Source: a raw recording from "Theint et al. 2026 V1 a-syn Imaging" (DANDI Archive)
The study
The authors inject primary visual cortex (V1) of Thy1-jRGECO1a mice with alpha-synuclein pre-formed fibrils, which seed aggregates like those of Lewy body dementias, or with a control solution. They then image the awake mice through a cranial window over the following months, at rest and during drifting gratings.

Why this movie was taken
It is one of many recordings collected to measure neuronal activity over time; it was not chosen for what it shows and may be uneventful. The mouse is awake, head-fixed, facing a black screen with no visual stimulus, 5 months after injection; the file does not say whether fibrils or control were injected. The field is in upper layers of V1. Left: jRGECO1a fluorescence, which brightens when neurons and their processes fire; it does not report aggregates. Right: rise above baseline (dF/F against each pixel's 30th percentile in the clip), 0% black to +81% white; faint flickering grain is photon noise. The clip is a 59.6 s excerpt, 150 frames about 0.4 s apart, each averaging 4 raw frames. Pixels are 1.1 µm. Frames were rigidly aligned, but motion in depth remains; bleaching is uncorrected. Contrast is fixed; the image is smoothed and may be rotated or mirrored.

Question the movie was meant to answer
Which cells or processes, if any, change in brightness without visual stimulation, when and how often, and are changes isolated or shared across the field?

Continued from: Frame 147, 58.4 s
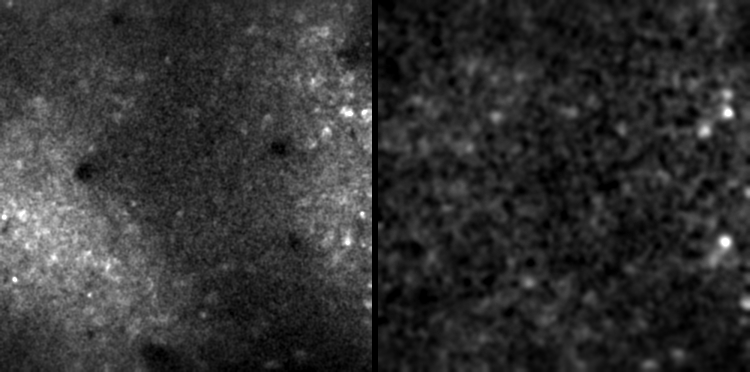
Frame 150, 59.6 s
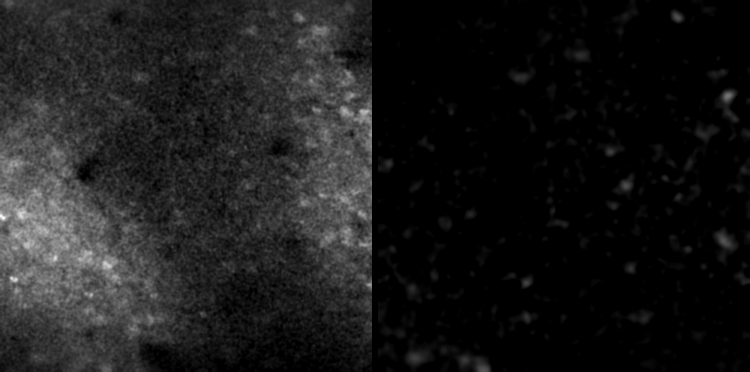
The right-patch neurons that jumped at 58.4 s now clear their calcium, so most of those gains were probably real bursts. The lower cell and two of the three upper neighbours dim at 58.8 s and again at 59.2 s, while signal remains raised across the field. That stepwise decay favours spiking over the depth-shift explanation left open earlier. The topmost neighbour falls steeply within one frame, which this fast indicator allows, but with a blurred field its burst is less secure. Meanwhile a cell at the lower margin of the left patch, faintly raised before, peaks at 59.2 s and is weak by 59.6 s, perhaps a modest burst. Structures smear sideways at 59.2 s, however, and signal collapses at 59.6 s, so movement blurs the final amplitudes.

The clip thus ends as it ran: brief bursts in sparse, mostly changing sets of cells, with a few right-patch cells that have repeatedly fired together. A field-wide swing of about 10% has also come and go, often without loss of focus, so some shared neuropil activity is likely though not proven. Movement makes exact event rates uncertain, and nothing here reveals whether fibrils were injected.

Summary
Thy1-labelled, mainly excitatory neurons in V1 fired sparsely without visual stimulation, presumably driven by recurrent, thalamic and arousal-related input. Each burst admitted calcium that bound jRGECO1a, then usually cleared within about a second.

One lower-left structure dominated at 0.0 s and soon faded. Bursts then passed among changing cells, with clusters at 6.8, 11.2–12.0, 22.0, 28.4, 38.0–38.4, 41.6–42.0, 56.0–56.4 and 58.4 s, separated by quieter stretches such as 22.8–23.6 and 35.6–36.8 s. The clusters were not all different: an upper and a lower right-patch cell, about 160 µm apart, rose together at 6.8, 25.2, 38.0, 41.6, 56.0 and 58.4 s, often with one or two neighbours. A right-border cell gave one of the largest rises at 57.2 s. By 59.6 s only weak signals remained.

Signal across the field also swung by about 10%. Some swings came with displaced tissue (5.6–7.2, 28.0, 38.0, 59.2 s). Others came with little or no loss of sharpness (4.4, 10.0, 11.6, 25.2, 32.4–32.8 s), sometimes strongest in one region and fading over about a second, as neuropil calcium would.

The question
The movie answers this largely. Scattered compact structures, many probably somata, change brightness without visual stimulation. Most events are isolated or staggered across about a second, and several cells fire more than once: one right-patch soma burst at 45.6 and 48.0 s, in sharp focus. Some activity is shared. The recurring right-patch pair stays tightly correlated (about 0.9) when blurred frames are left out, far above time-shifted comparisons, although a repeated shift to the same depth is not fully excluded. The 0.0 s frame shows a single dominant structure, 10.0 s a strong ring-shaped soma during a broad rise, and 41.2 s several separated cells raised together. Clear calcium decays are at 9.2–10.0, 45.6–47.2 and 58.4–59.2 s. The broad swings probably include shared neuropil activity, which in V1 is coherent over at least 200 µm [PMC5519560], but movement contributes to some, and a uniform change in collected light cannot be excluded. Activity in individual processes is unresolved, exact rates are uncertain in the blurred frames, and treatment cannot be inferred.

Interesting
1. A few right-patch cells repeatedly fired together (6.8, 25.2, 38.0, 41.6, 56.0, 58.4 s). Such ensembles occur in spontaneous V1 activity [PMC8376248], and common input or recurrent drive could bind them. Confidence in the recurrence is fairly high, in the cause low. Several of these times coincide with movement. Fast volumetric imaging over many minutes could test the group against shuffled data matched for depth.

2. Small puncta in the lower-left patch stay bright whenever focus permits, and the brightest almost disappear only at 28.0–28.8 s. They are probably lysosomal jRGECO1a, which accumulates in V1 neurons [PMC4846379] and in Thy1-jRGECO1a lines [PMC6181368]; lipofuscin is another possibility. Their persistence is fairly certain, their identity not. Spectral imaging and LAMP1 staining could distinguish these.

3. Clusters sometimes coincide with brain movement (6.8, 28.4, 38.0, 41.6, 58.4 s) but others do not (22.0, 45.6–46.0, 56.0 s). Arousal or motor activity might both move the brain and recruit neurons, but refocusing could mimic this. Confidence is low. Simultaneous pupil, face and running records, with a calcium-insensitive reference and depth tracking, would separate them.

